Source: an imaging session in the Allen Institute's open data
# Strong, fast gratings quieten most inhibitory neurons of upper visual cortex

Twenty-eight minutes into this recording, a mouse was sitting motionless in front of a series of bold, drifting stripes. The stripes stopped and the screen stayed grey. Within two seconds the inhibitory neurons of its primary visual cortex lit up. Nine in ten became more active, and the population stayed high for almost five minutes while the animal sat still.

A simple account of cortex predicts the opposite. Inhibitory cells pool the activity of their excitatory neighbours, so stronger input should recruit more inhibition. In the top 300 µm of this cortex, that rule held for only about half a second after a grating appeared. After that, the faintest gratings drove the most cells, and strong, fast gratings suppressed four cells in five. Two small groups stood out: one that fast gratings excited, and one that fired in large bursts during long rests.

## The circuit and the experiment

Cortical inhibition comes from several families of cells, known from other work. Parvalbumin (PV) cells inhibit the cell bodies of excitatory neurons, and somatostatin (SST) cells inhibit their dendrites. VIP cells mainly inhibit SST cells, which inhibit them in return. Neurogliaform cells, common in layer 1, spread a slow and diffuse inhibition. Because these families act on one another, a stimulus that excites one can silence another.

In this five-month-old male mouse, the calcium indicator jGCaMP8s was targeted to inhibitory neurons of all families. The recording does not say which cell belongs to which, so every family name attached to a cell below is a guess. It follows 410 cell bodies in eight planes, from 44 to 298 µm deep, spanning roughly layer 1 and layer 2/3. Each plane was sampled about 11 times a second.

The mouse had no task and ran on a disc about half the time. It saw 1,094 gratings, each drifting in one of eight directions for two seconds, with one second of grey between them. One kind of block varied contrast from 5% to 80% at a drift rate of 1 Hz, or one stripe cycle per second. The other held contrast at 80% and varied the rate from 1 to 15 Hz. Each block ran twice, with six minutes of grey at half time.

Stimulus times are aligned to the neural responses, which came 20 seconds after the logged times in all four blocks. The identities of the gratings were inferred from their numbering and checked against the responses. Activity is given as percent change from a cell's baseline fluorescence (ΔF/F), and differences in it as points. A response is the change from the moment just before a grating. Cells called excited or suppressed passed a statistical test corrected for the number of cells.

## A grey screen releases the population

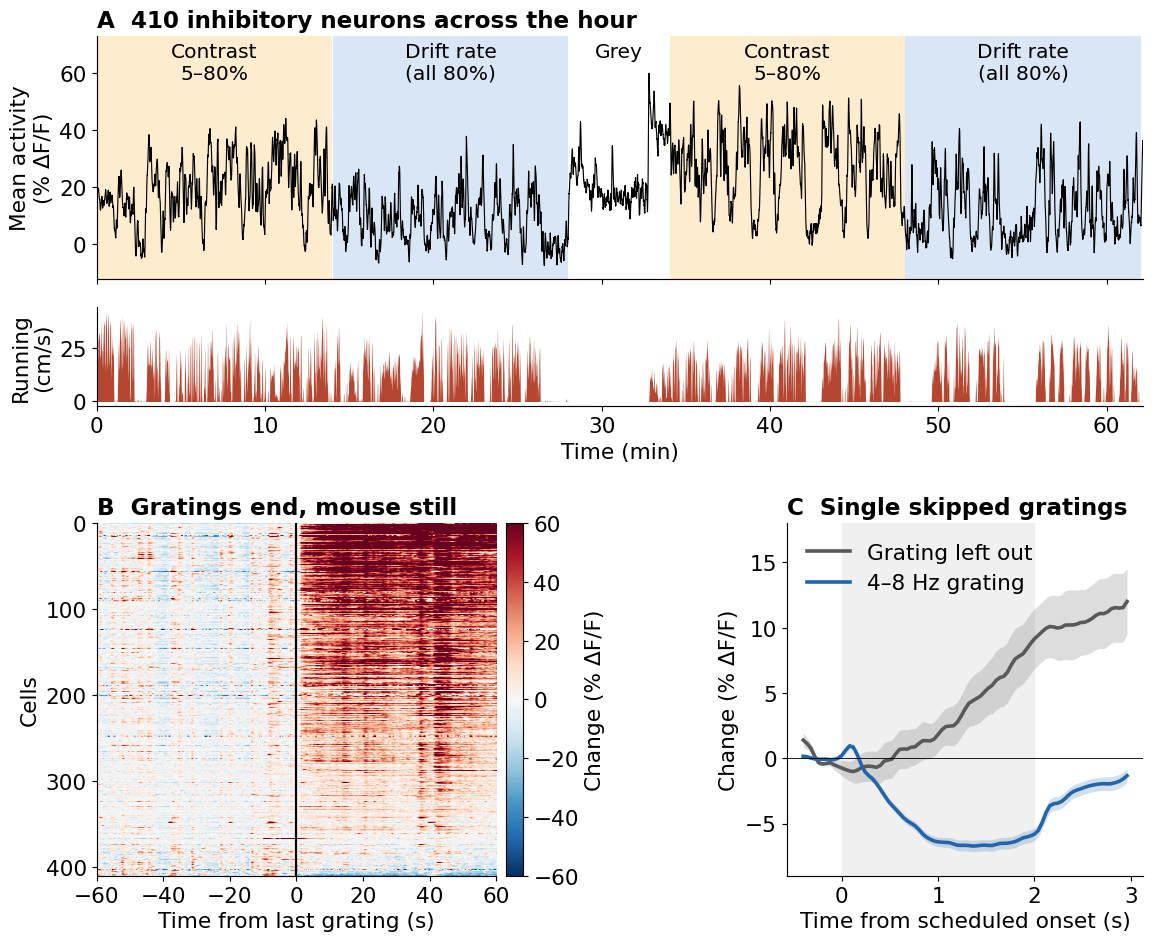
The mouse happened to stop running about 100 seconds before the half-time break, which separates the effect of the screen from that of locomotion. Mean activity was −2% during those last high-contrast gratings and 20% on the grey screen that followed (panels A and B). Most of the rise was complete in 1.5 seconds. It appeared at every depth, and 65% of cells gained more than 10 points, while only 5% lost more than 5. The step was about as large as the 18-point difference between running and sitting still.

Part of this was a passing overshoot, since activity averaged 27% in the first minute. But it was still about 17% in the fourth and fifth minutes. One layer 1 cell averaged 1% through the preceding 14 minutes of gratings and 130% on grey.

The release repeated after the session's last grating. Activity rose by 10 points in the three seconds before the running record ended, and by 23 soon after. Largely the same cells rose most (correlation 0.64). Even one skipped grating was enough (panel C). Activity climbed on 13 of the 15 such occasions in the drift-rate blocks, by 8 points on average.

The likely reading is that these cells are steadily active in front of a blank screen, and that a train of strong gratings holds them down. One second of grey is too short for them to recover. A startle at the missing stimulus could add to the first seconds, but would hardly last five minutes.

## Faint gratings win, after the first half second

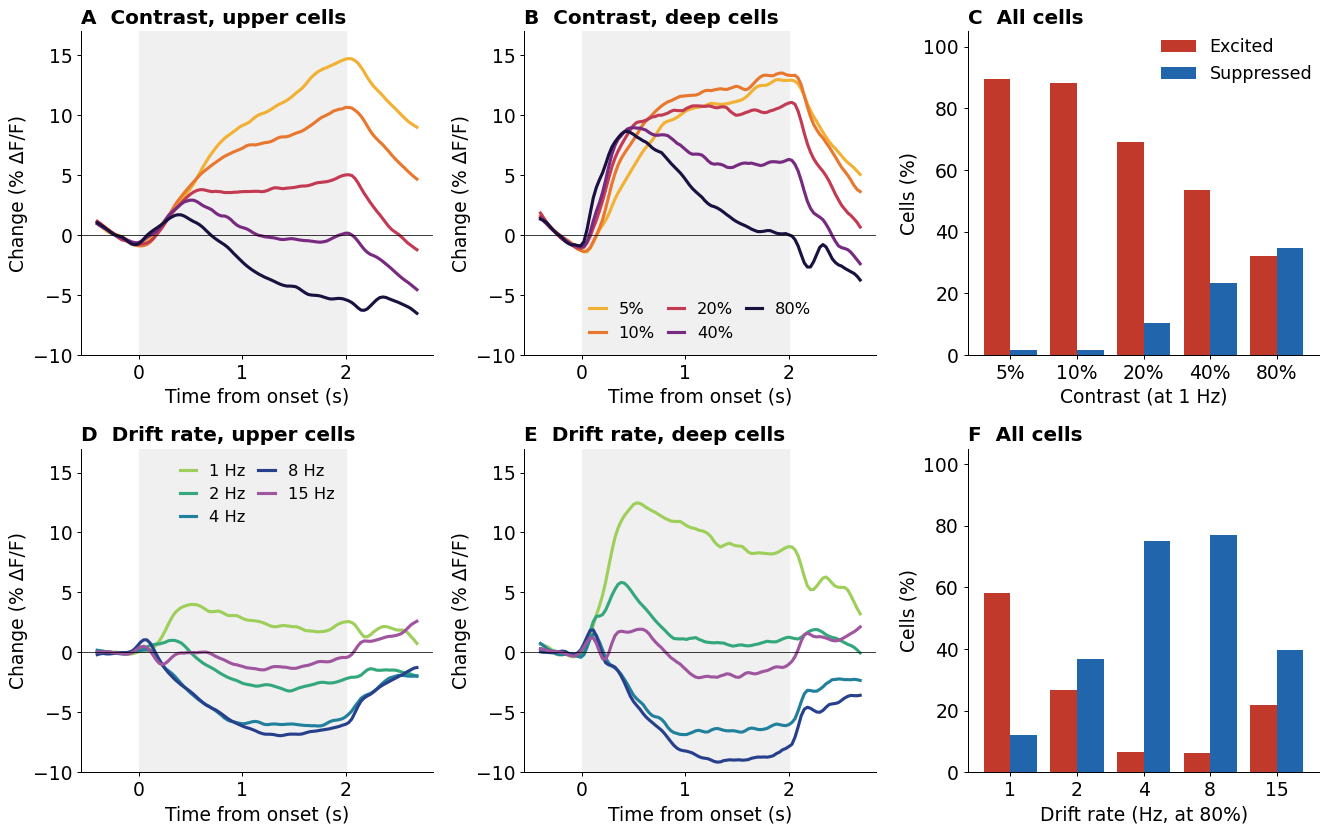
Gratings of only 5% contrast excited 90% of cells and suppressed six cells in all. Gratings of 80% excited 32% and suppressed 35% (panel C). The mean response fell at every step between them, from 9.7 points to 0.4. With running speed taken into account, 289 cells preferred the two faintest contrasts and 44 preferred the two strongest.

This preference developed during each grating. In the first 0.3 seconds the population behaved conventionally: 113 cells responded more to strong gratings and 34 to faint ones. By the last half second the counts were 31 and 326. The average responses to 5% and 80% crossed at about 0.5 seconds.

The preference also took minutes to appear. In the session's first two minutes, faint and strong gratings both raised activity by about 10 points in the running mouse. Between minutes 7 and 14 they gave 13 and 2 points, and the gap persisted after the break. Running speed did not explain the change, which may reflect adaptation or settling arousal.

Depth changed the balance (panels A and B). In the deep cells, at 238 to 298 µm, a strong grating produced a quick peak of 9 points that then drained away. In the upper cells, at 44 to 164 µm, the peak was only 2 points, and activity ended 5 points below where it began. Strong gratings excited 48% of deep cells but 16% of upper cells. That share jumped between 164 and 184 µm, where the microscope switches between its two beams, so optics may contribute. Faint gratings drove the upper cells up a slow ramp that was still rising when the stimulus ended.

The time course suggests two inputs. A fast excitation grows with contrast and is stronger at depth, nearer the main input from the thalamus. A slower suppression also grows with contrast and eventually overtakes it. Other work has found that VIP cells prefer faint gratings while SST cells prefer strong ones (Millman and colleagues, eLife 2020). Layer 1 neurogliaform cells are also reported to prefer low contrast (Huang and colleagues, 2024 preprint). Those families could account for the upper planes. What is surprising here is the breadth of the preference, which also held in 57% of deep cells.

The size of a response also depended on what came before. The same grating, 80% at 1 Hz, produced 0.4 points in the contrast blocks and 5.8 in the drift-rate blocks. On running trials it brought the population to the same average level in both, 23%, from starting levels of 23% and 14%. From trial to trial, though, about half of any head start survived. This grating seems to pull the circuit partway towards a particular level, so whether it looks excitatory depends on where the cells start.

## Suppression is deepest at 4 to 8 Hz

At high contrast, drift rate decided the sign of the response (panels D to F above). The mean was +5.8 points at 1 Hz, about zero at 2 Hz, −5.2 at 4 Hz and −6.1 at 8 Hz. At 15 Hz it returned to −0.6. Gratings at 4 to 8 Hz suppressed 334 cells, or 81%, including 95% of those in the top plane. All eight directions lowered the population mean. Of 299 cells suppressed in the first half of the session, every one dipped again in the second.

So widespread a dimming could be optical, because gratings dilate blood vessels and darken even fluorescent proteins that do not sense calcium (Yogesh and colleagues, eLife 2025). Three observations argue against this as the main cause. The fall began about 0.2 seconds after onset, following a brief rise, which is early for a vascular effect. Small bright specks in the deeper planes dimmed by about 1 point, against 5 for cell bodies in the same planes. And 310 cells remained suppressed after the glow of the surrounding tissue was fully subtracted.

The exact fraction is less secure. Counting only inferred calcium events, which probably capture steady firing poorly, gave 157 suppressed cells and 79 excited ones.

The suppression may trace the strength of the visual input. Mouse visual thalamus responds best at 3 to 4 Hz and favours faster rates than cortex does (summarised by Camillo and colleagues, Frontiers in Neuroscience 2020). On this guess, 15 Hz suppresses less because it is too fast to drive the pathway well, so it acts somewhat like a weaker stimulus.

## Running boosts the excitation and leaves the suppression

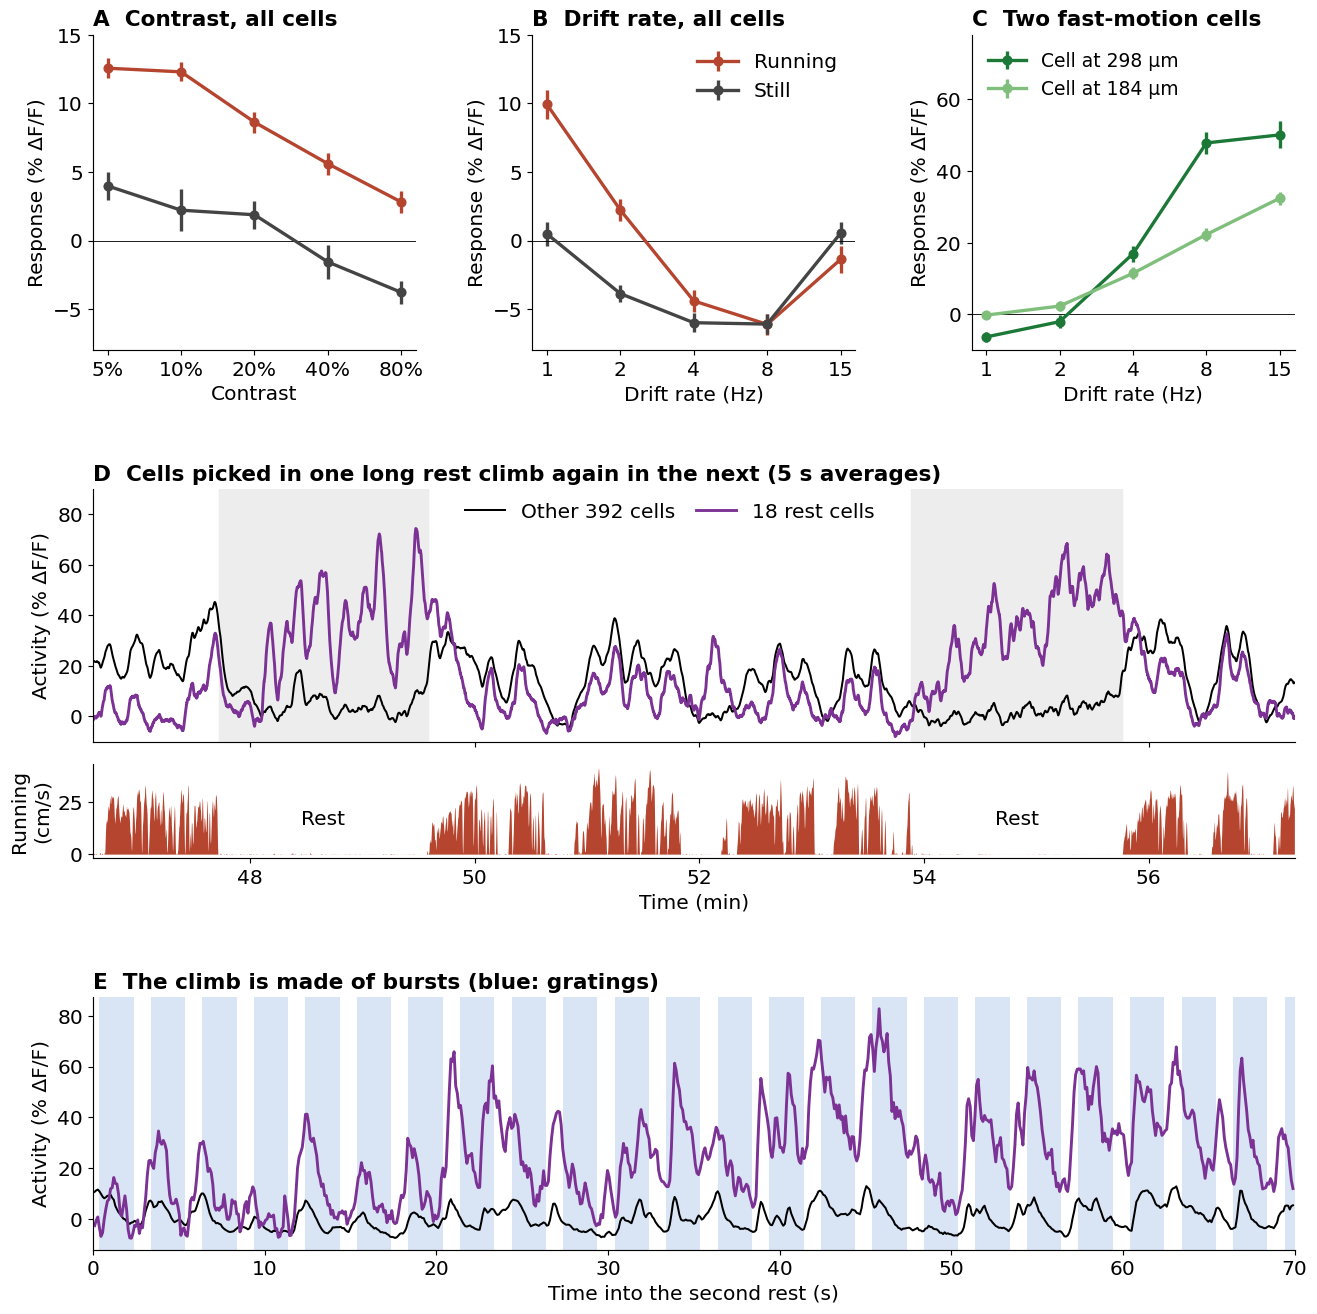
Running raised activity in 90% of cells and lowered it in 4%. This agrees with earlier findings that locomotion activates VIP, SST and PV cells alike during visual stimulation (Pakan and colleagues, eLife 2016).

Its effect on visual responses was selective (panels A and B). Faint gratings produced 12.3 points in the running mouse and 2.9 in the still mouse, a fourfold difference. The suppression by 4 to 8 Hz gratings was nearly the same in both states, −5.3 and −6.1 points. Average running speed did not differ between contrasts or between drift rates, so the tuning is not a by-product of the animal's pace.

During running, eight skipped gratings in the contrast blocks changed activity by only 0.3 points, so faint gratings truly excited the cells. In the still mouse, part of the small response may be recovery from the previous grating, although activity did fall again when a faint grating ended.

Running therefore seems to strengthen an excitatory route into these cells, perhaps through arousal signals such as acetylcholine, while the suppressive route works in either state. With no pupil record here, movement and arousal cannot be separated.

## A few deep cells rise while the rest fall

Thirty-four cells, 8% of the population, were excited by the 4 to 8 Hz gratings. Twenty-eight of them lay at 184 µm or deeper, in planes that held about half of all cells. Of 29 cells picked from the first half alone, 27 responded positively in the second. They also ignored the grey-screen release, losing 3 points while the suppressed cells gained 25.

Most were not specialists for fast motion, since two in three responded more at 1 Hz. Only nine clearly preferred the faster gratings, and panel C above shows two of the most striking. One, at 298 µm, was slightly suppressed at 1 Hz but gained about 50 points at 8 and 15 Hz. Another, at 184 µm, climbed steadily from no response at 1 Hz to 32 points at 15 Hz.

It is tempting to cast these 34 as SST cells that silence the rest, but as a group they fit poorly. They responded by 13 points during running and by only 1 during stillness, when the suppression was just as strong. And on trials when they responded more, the other cells were less suppressed (correlation about +0.6, allowing for running), although shared arousal could hide an inhibitory link. About a dozen fit better. They gained 7 points even in the still mouse, and reached half their peak in 0.3 seconds, before the suppression was half complete at 0.5 seconds.

The source therefore remains open. The suppressing cells may be these few, or may lie outside the imaged tissue. Or the majority may be losing excitation, because their excitatory neighbours or their thalamic inputs fall quiet. Mouse visual cortex is known to be stabilised by inhibition, a regime in which excitatory and inhibitory activity can fall together (Sanzeni and colleagues, eLife 2020).

## A few upper cells burst during long rests

When the mouse stopped running, most cells fell quiet. During a rest of nearly two minutes late in the session, 18 cells instead began to rise after about 20 seconds and passed their running level (panel D above). Seventeen lay at 164 µm or above, seven of them in the top plane.

That rise coincided with a change of block, but all 18 climbed again in the next long rest, which had no such change and played no part in choosing them. They gained 35 points on average, against 5 for the other cells, and reached 44%, compared with 10% during running in the same block. The group has no sharp edge, since 31 other cells also gained more than 20 points in that rest. In a shorter rest at minute 42, the 18 gained 31 points.

The climb was built from abrupt bursts of about 40 points, roughly one every three seconds (panel E above). Half came 0.2 to 0.4 seconds after a grating appeared or vanished. The other cells joined the same bursts at about a quarter of the size, so these 18 seem to magnify an event shared across the circuit.

Stillness alone was not sufficient. In two rests during gratings in the first half of the session, the 18 cells changed by only −1 and +7 points. Nor does a simple closing of the eyes fit well, since 4 to 8 Hz gratings still lowered their activity by 13 points during the two late, long rests.

My guess is that these cells follow a slide into drowsiness, which came more readily late in the hour. One neurogliaform subtype is known to fire most in the synchronised, low-arousal state of cortex (Bugeon and colleagues, Nature 2022), and would suit their shallow position. The evidence here amounts to a handful of rests.

## Direction is coded stably, but across many cells

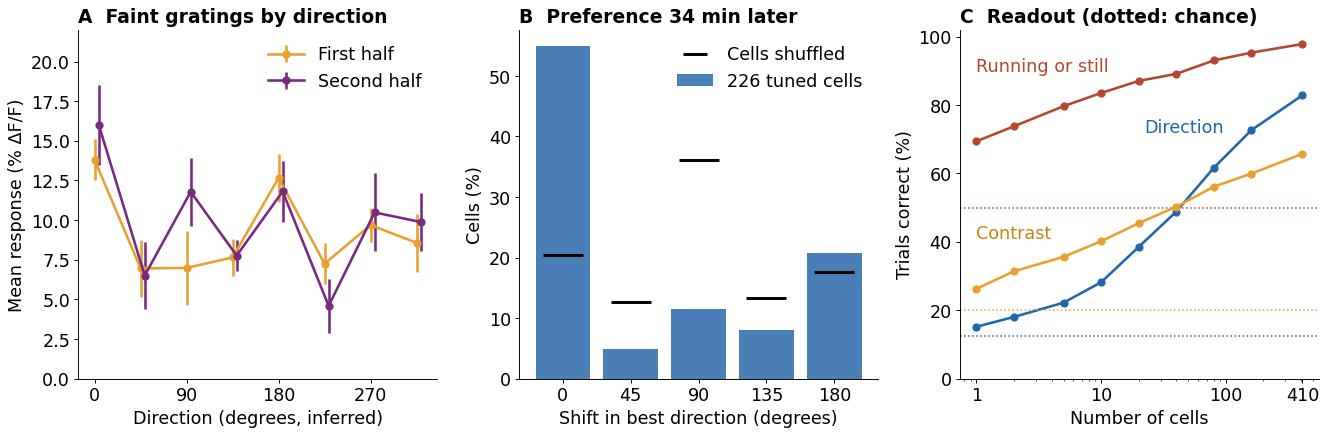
Beneath these shared swings, the cells carried detailed visual information. Direction affected the responses of 84% of them in the contrast blocks. Faint gratings drove the population better when they moved horizontally or vertically than obliquely, 11.5 points against 7.5 (panel A). The best direction in both halves was the one inferred to be front-to-back, the bias that Millman and colleagues found in VIP cells. Here the bias was modest, and its lead over the opposite direction was not statistically secure.

Preferences held over the 34 minutes between contrast blocks (panel B). Of 226 cells tuned in the first, 55% kept exactly the same best direction, against 20% expected by chance. Of those that changed, nearly half, twice the chance share, switched to the opposite direction, which has the same stripe orientation. Across all cells, direction tuning curves matched as well between halves (median correlation 0.75) as between interleaved trials (0.72). The changes therefore look like trial noise, with no sign of drift.

A linear readout trained on one half of the session and tested on the other shows how widely each signal is spread (panel C). Against a chance level of 50%, one randomly chosen cell told running from stillness on 69% of trials, ten cells on 84% and all cells on 98%. Direction needed far more. Against a chance level of 12.5%, ten random cells gave 28%, forty gave 49% and all 410 gave 83%. The ten best-tuned cells gave 52%, as did the surrounding tissue alone. The five contrasts and the five drift rates were each identified about 65% of the time.

Even at 5% contrast, direction was read correctly on 75% of trials. It was also read on 81% of trials at 80% contrast, when the mean response was near zero. At 8 Hz, where suppression was deepest, the cells' activity levels still gave it on more than half of trials. Probably each cell inherits a fixed bias, small in most and strong in a few, from the excitatory cells that feed it, and many such biases add up to a precise signal.

## What this suggests about the circuit

In this one mouse, most upper-layer inhibitory cells were most active when the animal ran and the screen was faint or blank. They were least active when it sat before strong, fast motion. If many of them are VIP cells, their activity would free excitatory neurons from inhibition and amplify weak signals, as Millman and colleagues proposed. Strong input would then switch that amplifier off within about half a second.

That function remains a guess, and fewer active inhibitory cells need not mean less inhibition onto excitatory neurons. Calcium imaging may also under-report fast-firing PV cells. What the session does show is that a grey screen is an active condition for this population, and that much of its response to strong visual input is a decrease.

